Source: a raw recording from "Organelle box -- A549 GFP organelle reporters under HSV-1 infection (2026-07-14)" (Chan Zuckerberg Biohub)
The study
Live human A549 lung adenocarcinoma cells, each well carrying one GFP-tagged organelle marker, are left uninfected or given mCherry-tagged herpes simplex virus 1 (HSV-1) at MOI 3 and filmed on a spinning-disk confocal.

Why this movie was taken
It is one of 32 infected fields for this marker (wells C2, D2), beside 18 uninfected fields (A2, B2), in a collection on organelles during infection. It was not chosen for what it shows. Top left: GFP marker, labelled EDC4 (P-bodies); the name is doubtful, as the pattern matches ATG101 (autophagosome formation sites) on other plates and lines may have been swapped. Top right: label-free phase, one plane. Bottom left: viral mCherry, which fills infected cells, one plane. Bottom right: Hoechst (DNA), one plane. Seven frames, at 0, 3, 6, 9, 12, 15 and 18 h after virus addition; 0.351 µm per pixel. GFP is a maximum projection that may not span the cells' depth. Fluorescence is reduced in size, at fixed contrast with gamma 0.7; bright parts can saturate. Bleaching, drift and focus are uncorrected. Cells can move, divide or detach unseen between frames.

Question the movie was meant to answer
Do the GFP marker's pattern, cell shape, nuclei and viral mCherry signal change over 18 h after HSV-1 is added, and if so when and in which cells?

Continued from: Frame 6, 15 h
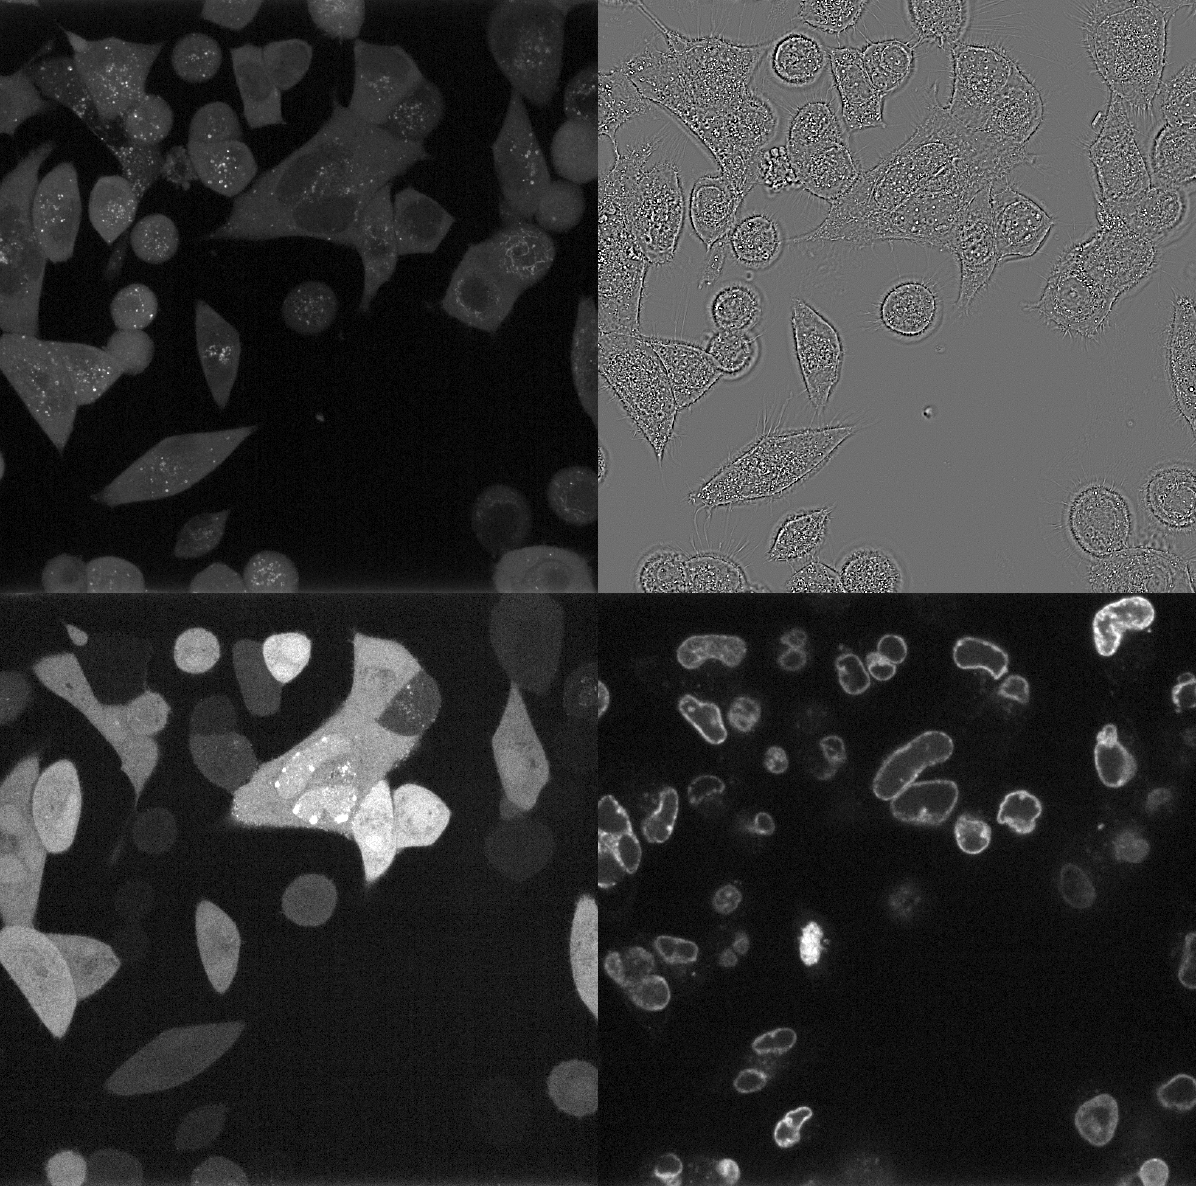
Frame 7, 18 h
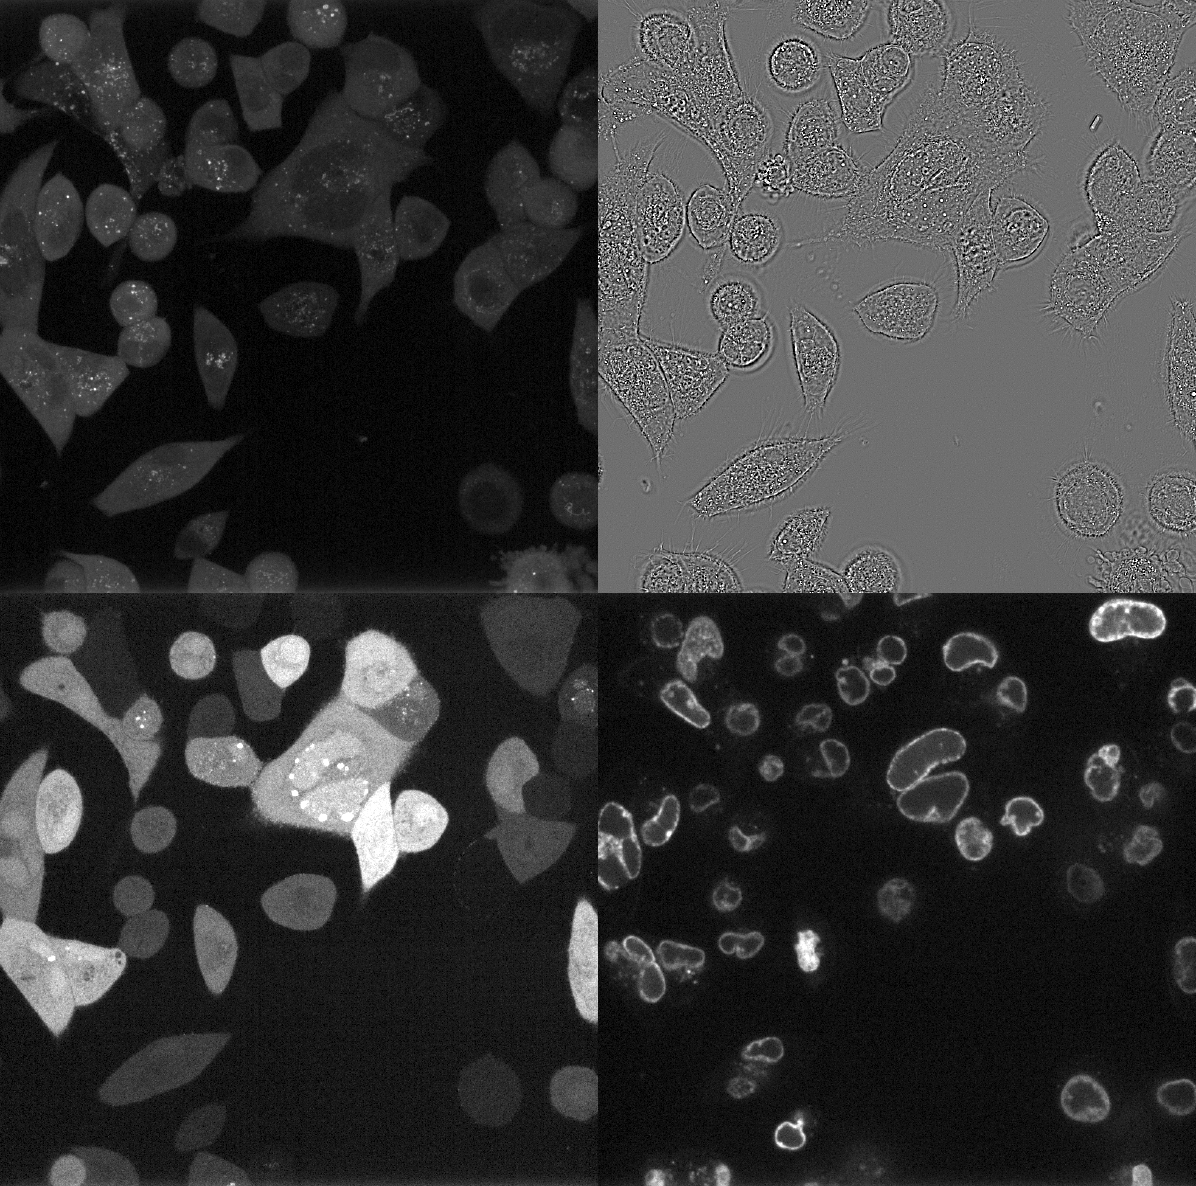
The virus has now reached nearly every cell in view at the level of the reporter, while advanced cells reorganise viral protein. The rounded pair beside the left sheet is now clearly mCherry-positive, and the upper-right cell has spread and brightened as its chromatin opened into a fuller rim, consistent with late replication-compartment growth. The cell left of the central binucleate cell has brightened and gained intense mCherry bodies; similar bodies appear in a small upper-left cell. In the binucleate cell they are mostly discrete spots along the nuclear outlines, probably viral assemblies or aggregates. About half the sharply imaged nuclei are now strongly hollow.

The arched upper neighbour has rounded, is brighter than the central cell and has a distinct border, so it remains a separate cell.

On the right, one of the few cells without internal mCherry is outlined by a broken line of faint mCherry spots continuing from its positive neighbour. This could be a thin process of that neighbour or viral material on the negative cell's surface.

The isolated rounded cell has respread with clustered marker puncta, while the right-hand cell's marker threads have dispersed into fine dots as mCherry rose. At the bottom right, an mCherry-negative cell has become ragged and blebbed, probably dying or retracting. Marker and shape responses therefore remain cell-specific.

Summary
HSV-1 takes over these A549 cells asynchronously, building up viral protein while reorganising their nuclei. At 0 h the cells form a flat, patchy sheet with textured chromatin and cytoplasmic marker puncta. By 3 h one cell at the gap's edge shows barely detectable mCherry; about five are clearly positive by 6 h, at least a dozen by 9 h, and nearly all by 18 h, at widely differing levels. Chromatin thins to rims around dark interiors in the first cells at 6 h, in nearly half the sharply imaged nuclei at 9 h and about half at 18 h. This fits replication compartments displacing host DNA, as known from other work (PMC6832731), though they are not labelled here. From 6 h the sheet retracts: cells cover about 65% of the field at 0–3 h, 54% at 6 h and 34% at 18 h. Many round up, some respread and most stay attached. Two central cells, separate at 6 h, probably fuse by 9 h; their mCherry then gathers from fine puncta into large bodies along swelling nuclei by 12 h. The upper neighbour stays separate. Marker puncta fade and return in the central cell and persist or cluster in others.

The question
The movie answers it well for virus, nuclei and shape, less for the marker. mCherry is absent at 0 h, just detectable in one cell at 3 h and rises to 18 h, in different cells at different times. Hollow nuclei appear from 6 h, usually but not only in clear positives; two uninfected fields checked had none. Those fields also spread from just over half to more than 80% coverage, while this field and two other infected ones retracted. Net retraction is therefore linked to virus addition, even though it includes cells not yet showing mCherry; the small shifts at 3 h can't be assigned. The marker shows no uniform response: puncta dim in the central cell at 12 h but stand out again by 15 h, persist in other positives, and their density relative to diffuse signal doesn't fall. Diffuse GFP falls about 30% from 6 to 18 h, against 13% or less in the two uninfected fields, so bleaching alone is an unlikely explanation; reduced host protein synthesis, rounding or focus could contribute. Whether these are P-bodies or autophagosome sites stays unresolved.

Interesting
1. Early expression does not ensure high expression. The gap-edge cell, with abnormal compact DNA from the start, is the first to show mCherry, at 3 h, but it levels off by 12 h, only about a quarter above its 9 h level, while later starters overtake it. Its chromatin may not support full viral replication. The plateau is fairly clear, the cause a guess; comparing reporter kinetics and ICP8 labelling in cells with compact and normal nuclei would test it.

2. mCherry bodies may mature in a sequence. Fine puncta at 9 h precede large bodies at the nuclear edge by 12 h in the central cell, and the cell to its left goes from fine puncta at 15 h to intense bodies at 18 h; the dimmer upper-right neighbour carries fine puncta from 12 h. These could be viral assemblies or aggregates. Confidence is moderate for the sequence, low for identity; z-stacks with capsid, lamin and lysosome markers would help.

3. Chromatin rims can come before or without bright mCherry, as in the upper-left spindle cell at 6 h, when its mCherry was only borderline, and the bottom-right rounded cell, faint at 15 h and still dim at 18 h. Since uninfected fields lack such rims, the reporter probably lags replication, though infection-related stress is possible. Confidence is moderate; ICP4 and ICP8 staining would distinguish these.

